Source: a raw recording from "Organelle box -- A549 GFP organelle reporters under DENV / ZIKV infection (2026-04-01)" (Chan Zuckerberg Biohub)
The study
Live A549 human lung adenocarcinoma cells, each well carrying one GFP-tagged organelle marker (SEC61B, TOMM20, EEA1 or CLTA), were imaged in 3D every 6 h on a spinning-disk confocal. Wells were uninfected, or infected with Dengue or Zika virus, two replicate wells per condition for this marker.

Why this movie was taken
It is one of 17 Zika fields with the CLTA marker (well D6), part of a collection comparing organelles with and without infection; it was not chosen for what it shows. Left: GFP-tagged CLTA, marking clathrin-coated vesicles, as a maximum projection that may not span the whole cell depth, gamma 0.7, brightest parts may saturate. Right: label-free phase of the same field, one plane, reconstructed from brightfield. Four frames, at 0, 6, 12 and 18 h after the first; 0.352 µm per pixel. Filming began a few hours after virus was added; exact delay and dose are not given. No channel reports which cells are infected. Cells can move, divide or detach unseen between frames. Bleaching, drift and focus are uncorrected. Fields of one well may overlap and are not independent replicates.

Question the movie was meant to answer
Do CLTA distribution, cell shape and cell coverage change over 18 h in a Zika-exposed well, and how does this compare with uninfected and Dengue wells?

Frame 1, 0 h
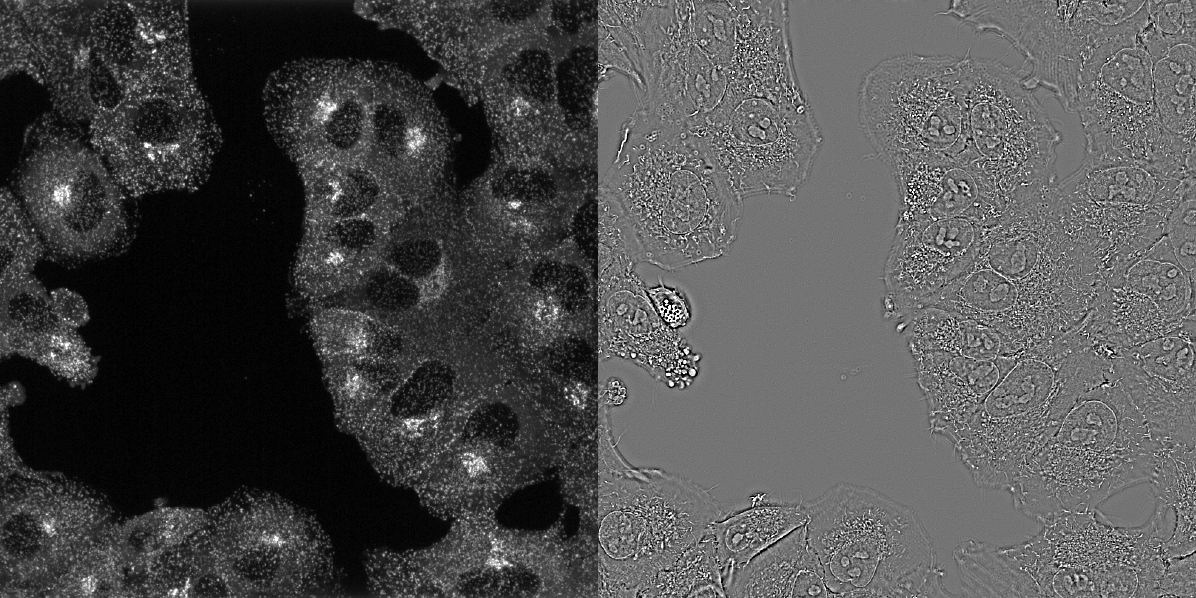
These A549 lung epithelial cells carry GFP on clathrin light chain A, a subunit of the coat that bends membrane into vesicles. Coats assemble at the plasma membrane to take in receptors and their cargo, and at the trans-Golgi network and endosomes to sort proteins. Uncoating then returns clathrin to the cytosol for reuse.

All three pools look normally organised here: fine CLTA puncta dot each cell out to its margin, probably mostly coated pits and vesicles; a denser cluster sits beside most nuclei, where the trans-Golgi and recycling endosomes normally gather; and a dim cytosolic haze leaves the nuclei dark. The puncta over nuclei probably lie on membrane above or below them, collapsed by the projection. A large right-sheet cell, apparently with two adjoining nuclei, has a broader, fainter patch instead of a tight cluster.

In other work, Zika can enter through clathrin-mediated endocytosis, though caveolae may also serve in glioblastoma cells [PMC7069030]; it replicates on ER membrane and leaves through the Golgi, so infection could touch this machinery early and late. Filming starts hours after exposure, so much of the first entry may be over.

Most cells are flat, with smooth nuclear outlines and distinct nucleoli, joined in sheets around a cell-free gap covering about a third of the field. At the left of the gap, a spread cell with an intact nucleus and a bright CLTA cluster blebs at its free end, more like a stressed or retracting edge than a dead cell. Beside it a rounded, vacuole-filled cell keeps CLTA puncta and looks closer to detaching or dying. Nothing here ties either to virus.

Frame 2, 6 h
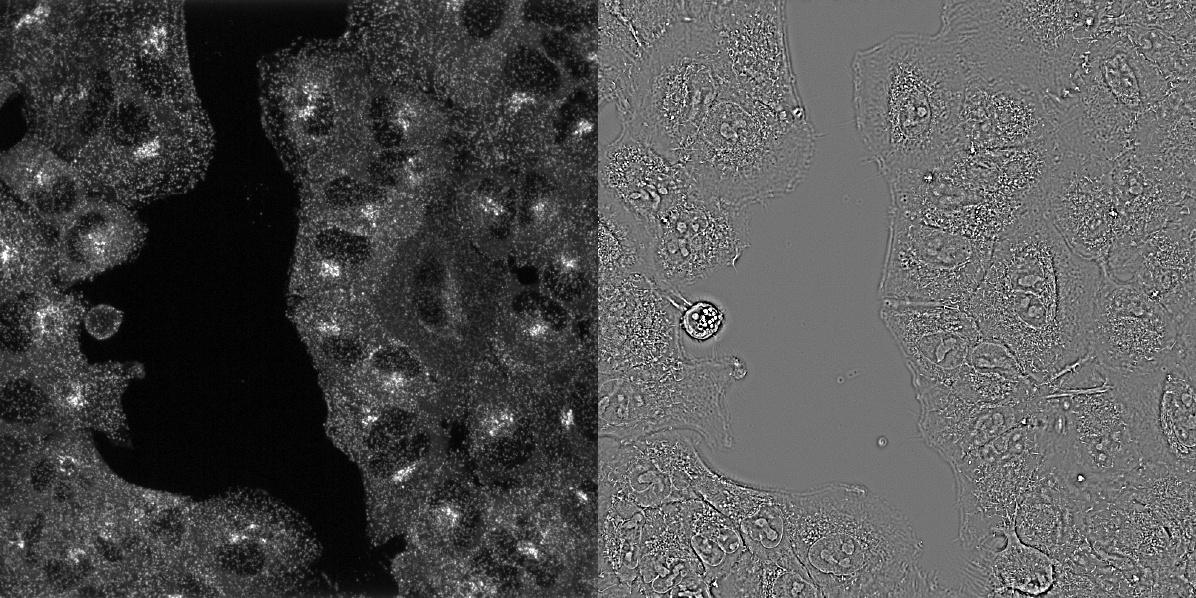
The epithelial sheets are spreading into the free space, so the gap has narrowed from about 32% to 22% of the field. Cells on the left and lower left have joined along a continuous curved margin, the lower part of the right sheet has moved inward, and the cleft and small holes within that sheet have largely closed. Lamellipodial crawling and flattening probably drive this, perhaps helped by division, though six-hour sampling shows no mitosis directly.

Where the spread cell had blebbed, flat cytoplasm with CLTA puncta and juxtanuclear clusters now extends, and a small bleb remains at the tip of one lamella. That cell may have respread, or a neighbour may have replaced it. The round, vacuole-filled cell seen beside it at 0 h, or one very like it, is still round, about 15 µm across, with CLTA puncta and a rim. Ordinary mitosis would rarely hold a cell round for six hours and does not fill it with vacuoles, so detachment or slow death fits better.

Clathrin pools persist in most cells. The large right-sheet cell, apparently with two nuclei, now shows only a diffuse perinuclear haze, fainter than its patch at 0 h, possibly from dispersed Golgi or endosomal membrane. Its infection status is unknown, and there is no general virus-like collapse.

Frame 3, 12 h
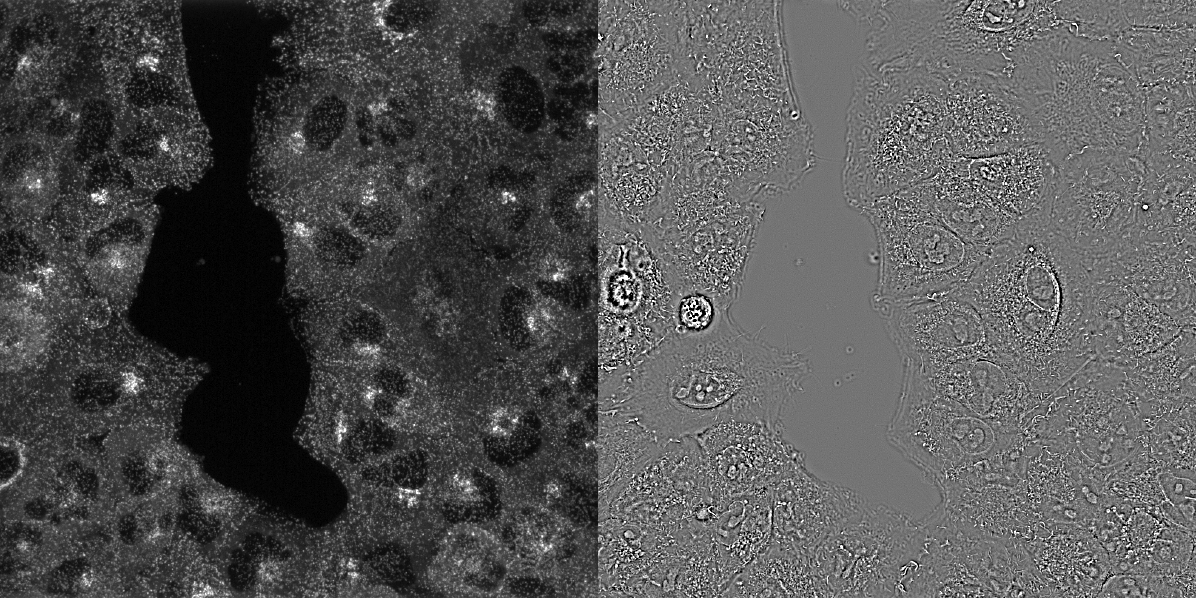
The left sheet is doing most of the closing: its margin advanced about 12 µm on average, the right margin about 5 µm. Its cells have filled the notches between them, and its lower part has met the right sheet, sealing the bottom of the gap. One edge cell, if it is the same cell as before, has advanced roughly 20 µm with its juxtanuclear CLTA cluster on the gap side of the nucleus, as at 6 h, and puncta reaching its ragged tip. In other migrating cells the Golgi often faces the front and may direct membrane traffic there, though not always [PMC10629497].

The round vacuolated cell has stayed in place while lamella spread around or under it. It is slightly smaller, and its CLTA rim is still distinct against the brighter cells around it, so if it is dying it has not lost its coats. At the far left, another round granular body, about 14 µm across, has appeared over the sheet. Ordinary CLTA clusters lie beneath it, and a broad CLTA haze with no dark nucleus lies just beside it, probably in a thick or rounding neighbour.

The large right-sheet cell still shows two nuclei and no compact cluster, and its haze is weaker again, so its clathrin has been loose since at least 6 h. Most other cells keep puncta and clusters, with no virus-specific change evident.

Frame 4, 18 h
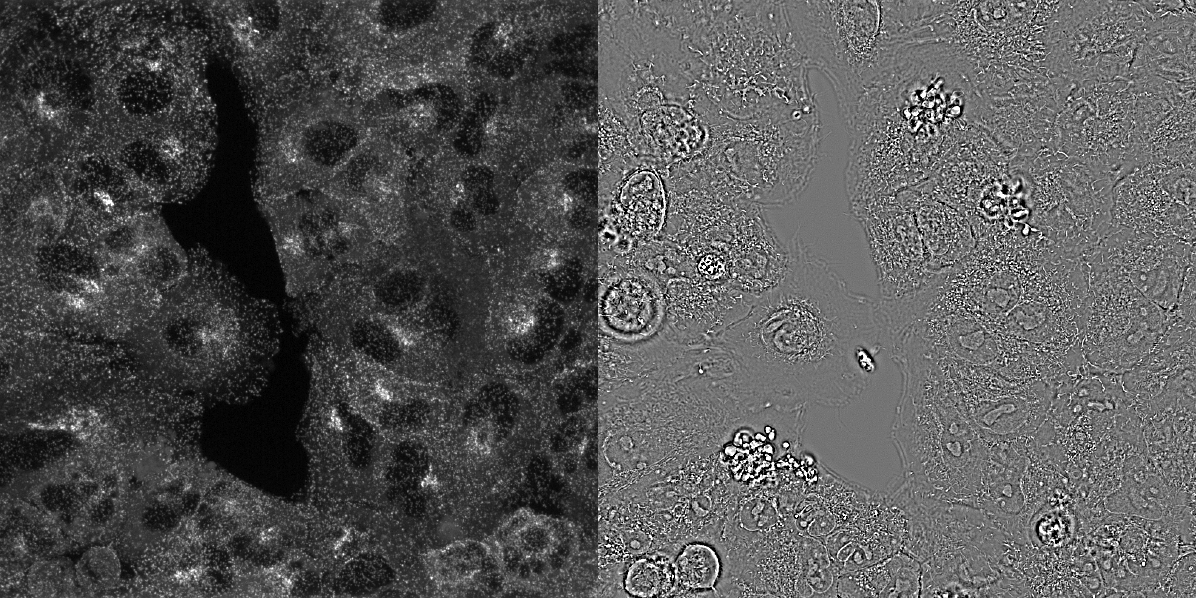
The gap keeps closing, to about 6% of the field, while signs of cell death increase. The sheets have joined across its top, sealing the upper end, and the bottom has sealed further, so the space is now enclosed. From the left, an edge cell spreads a broad, puncta-studded lamella to within a few µm of the right sheet, and the two phase margins appear to touch, nearly cutting the gap in two. If it is the earlier leader, its CLTA cluster still faces the gap but is looser, possibly because trans-Golgi or endosomal membrane has spread out.

New blebbed, granular bodies lie on both sheets, suggesting apoptosis, and several more cells at the far left have rounded. The bodies carry at most a smooth CLTA haze without distinct puncta, perhaps because coats are lost or the bodies lie above the projected slices. Under and beside the body high on the right sheet, CLTA puncta continue up to an intact dark nucleus, so this debris probably rests on living cells. Two adjoining round cells at lower left could be a recent division or detaching cells. Two neighbouring lower-right cells have CLTA along their margins and around dark hollows instead of compact clusters; they may be thick, rounding or stressed.

Two nuclei lie where the large dispersed cell was, with a compact cluster close by, but that cluster could belong to a neighbour. Most flat cells keep puncta, though clusters are dimmer. Mean CLTA over the cells has hardly changed, so bleaching alone explains this poorly; crowding, focus or redistribution fit better. Zika could contribute to the death, but nothing in this field shows it.

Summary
Clathrin coats containing CLTA bend membrane into vesicles at the cell surface, trans-Golgi and endosomes, then disassemble for reuse. At 0 h most cells in this Zika-exposed A549 well have scattered puncta, a cluster beside the nucleus and a weaker cytosolic haze. This arrangement persists in most cells, so the machinery stays organised even as the cells move.

The epithelium meanwhile covers free space, mainly from the left. By 6 h the left-hand cells have joined into a continuous margin, by 12 h the sheets have met at the bottom, and by 18 h they have met at the top while a broad lamella nearly cuts the remaining gap in two. Crawling and spreading probably drive closure; division could contribute but no clear mitosis is caught.

A rounded, vacuole-filled cell is present from 0 h and probably persists to 12 h. Several blebbed, granular bodies and more rounded cells appear by 18 h, suggesting more death. One large, apparently binucleate cell has a loose CLTA patch at 0 h and only haze at 6 and 12 h. No cell's infection status is known.

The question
The movie answers partly. Coverage rises in every interval: free space falls from 32% of the field to 22, 14 and 6%. Shape changes too, as edge cells flatten and extend lamellae while a minority round up or bleb, most obviously at 18 h. CLTA keeps its general layout, but the juxtanuclear clusters become dimmer and smaller.

Other fields help. Two uninfected fields show the same cluster dimming (cluster area falls from about 5.5% to 3% of cell area, against 5.8% to 3.8% here) while mean CLTA stays nearly steady, so it is not a Zika effect. Closure is not specific either: one uninfected field goes from 35% to 6% free space, the other only from 27% to 18%. Death differs more: strongly refractile bodies cover about 4% of this field at 18 h, below 0.3% in both uninfected fields, 1.4% in a Dengue field and about 0.7% in two other Zika fields, one from this well. Death is thus higher here than in those controls but patchy within the Zika condition, and six fields cannot assign it to virus. In other work, low-dose Zika left wild-type A549 coverage unaffected over six days, with apoptosis when RIG-I was missing [PMC7349056]; the dose here is unknown.

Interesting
1. Loose clathrin in a binucleate cell: the large right-sheet cell has a broad patch at 0 h that fades to haze by 6 and 12 h. This could mean scattered trans-Golgi or endosomes, from infection, stress or abnormal ploidy. Since it was already loose at 0 h, its two nuclei are as good an explanation as virus. Zika can disperse the Golgi in other vertebrate cells at 48 h [PMC8648732]. The pattern is fairly secure to 12 h, its cause unknown. Staining for viral envelope protein, TGN46 and DNA would separate these.

2. Clathrin facing the free edge: a left-sheet cell at 6 and 12 h, and an edge cell at 18 h that may be the same one, hold their CLTA cluster on the gap side of the nucleus. This could reflect traffic directed to the front. Confidence is low with one or two cells; minute-scale tracking with a Golgi marker, then disrupting Golgi orientation, would test it.

3. Death without obvious breaks in the sheet: at 18 h granular bodies lie over continuous cells, suggesting neighbours closed beneath extruded cells, or debris landed there. Apoptosis is plausible, extrusion a guess. Caspase-3/7 reporter imaging, full-depth stacks and viral staining, compared with uninfected wells, would test both.

